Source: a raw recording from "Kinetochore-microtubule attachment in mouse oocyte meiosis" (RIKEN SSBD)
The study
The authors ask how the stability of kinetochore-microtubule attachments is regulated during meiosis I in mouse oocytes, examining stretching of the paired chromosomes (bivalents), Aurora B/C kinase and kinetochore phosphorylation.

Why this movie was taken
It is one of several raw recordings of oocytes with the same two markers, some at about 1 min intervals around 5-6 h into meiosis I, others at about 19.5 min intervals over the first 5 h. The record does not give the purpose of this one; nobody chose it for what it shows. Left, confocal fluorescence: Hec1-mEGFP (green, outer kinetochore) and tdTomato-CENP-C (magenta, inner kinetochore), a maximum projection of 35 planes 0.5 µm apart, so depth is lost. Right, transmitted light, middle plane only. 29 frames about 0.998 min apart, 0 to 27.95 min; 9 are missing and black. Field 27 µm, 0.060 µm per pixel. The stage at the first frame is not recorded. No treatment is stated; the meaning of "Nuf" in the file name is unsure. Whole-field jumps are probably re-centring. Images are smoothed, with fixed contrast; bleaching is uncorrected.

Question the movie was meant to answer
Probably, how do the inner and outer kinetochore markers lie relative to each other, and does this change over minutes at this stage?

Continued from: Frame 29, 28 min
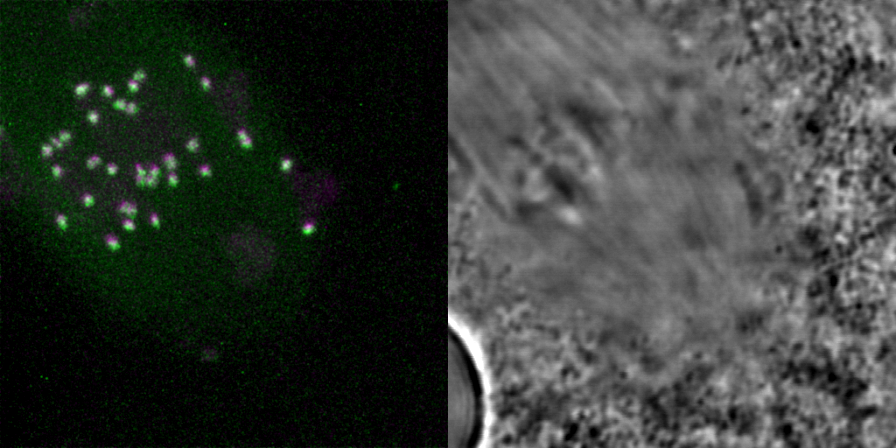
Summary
Kinetochore-bound microtubules hold bivalents in the spindle and, by growing and shrinking, reposition them. This oocyte has a bipolar-looking spindle with most chromosomes in its middle, two loose kinetochore bands facing the poles, and an unaligned pair near each end (0-6 min), which suggests late prometaphase. One flank bivalent spans about 6.1-7.0 µm while in view, implying sustained two-way pull. An outlying flank kinetochore moves repeatedly toward and away from its pole, with its largest retreat at 16-18 min. The array rocks back and forth within about 6-7°, with little net turn; the spindle or the whole oocyte may be moving.

The span between end pairs falls from about 26 µm (0-1 min) to 20.4 µm (23 min) and 18.5 µm (27 min). The Hec1 haze also shortens, from about 29 to 25 µm, so spindle shortening or tilt may account for part of this, but both pairs also move inward from its ends. The near-end pair spreads from about 1.6 to 2.9 µm and swings from nearly across the spindle to within about 20° of its axis; its approach at 23 min partly reversed at 24 min. The opposite pair widens from about 1.9 to 4.1 µm, and from 24 to 28 min its gap to the nearest flank kinetochore falls from 4.7 to 2.8 µm. Both probably begin to biorient, but neither reaches the equator. No anaphase occurs.

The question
The movie answers largely. Hec1 and CENP-C mark essentially every kinetochore and overlap throughout. A shared offset pushes Hec1 the same way in the whole field, so single kinetochores cannot be read for facing. With it removed, Hec1 lies on average about 40-50 nm poleward of CENP-C in each half of the main group. The sign is the same in all twenty frames, with no comparable step across the spindle, and two other oocytes at this stage show the same order. The outer layer therefore faces the poles, and the separation shows no consistent change over 28 min. Projection shrinks the distances, and CENP-C on chromatin may pull its centre inward, so they are not true layer spacings. CENP-C brightness roughly halves while Hec1 falls less; bleaching is uncorrected, so this is not evidence of changing composition. Apparent Hec1 losses (7, 14, 15 min) were not sustained where followed. Kinase activity, phosphorylation and attachment stability are not measured.

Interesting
1. Both end pairs spread and come to lie closer to the spindle axis while approaching the main group; the opposite pair roughly doubles its separation. Each may be one bivalent gaining two-way attachment, with stretch preceding congression. Moderately sure; depth tilt could contribute. Full three-dimensional tracking with labelled microtubules, and cold treatment to reveal stable fibres, would test this.

2. The outlying flank kinetochore reverses several times, by about 0.5-1.1 µm per minute. This suggests one attachment switching between microtubule growth and shrinkage. Fairly sure of the movement, less of the cause. Faster three-dimensional imaging of both homologues, with and without Aurora B/C inhibition, would show whether partners move in concert and whether the kinase affects switching.

3. Several faint diffuse patches carrying both signals, without kinetochore spots, persist poleward of the main group on both sides and broadly travel with the array. Similar patches, mainly CENP-C-tinged, appear near the spindle ends in two other oocytes at this stage, so they are not peculiar to this cell. They could be pole-associated material, vesicles or autofluorescence. Their identity is a guess. Pericentrin labelling and unlabelled control oocytes would distinguish these.

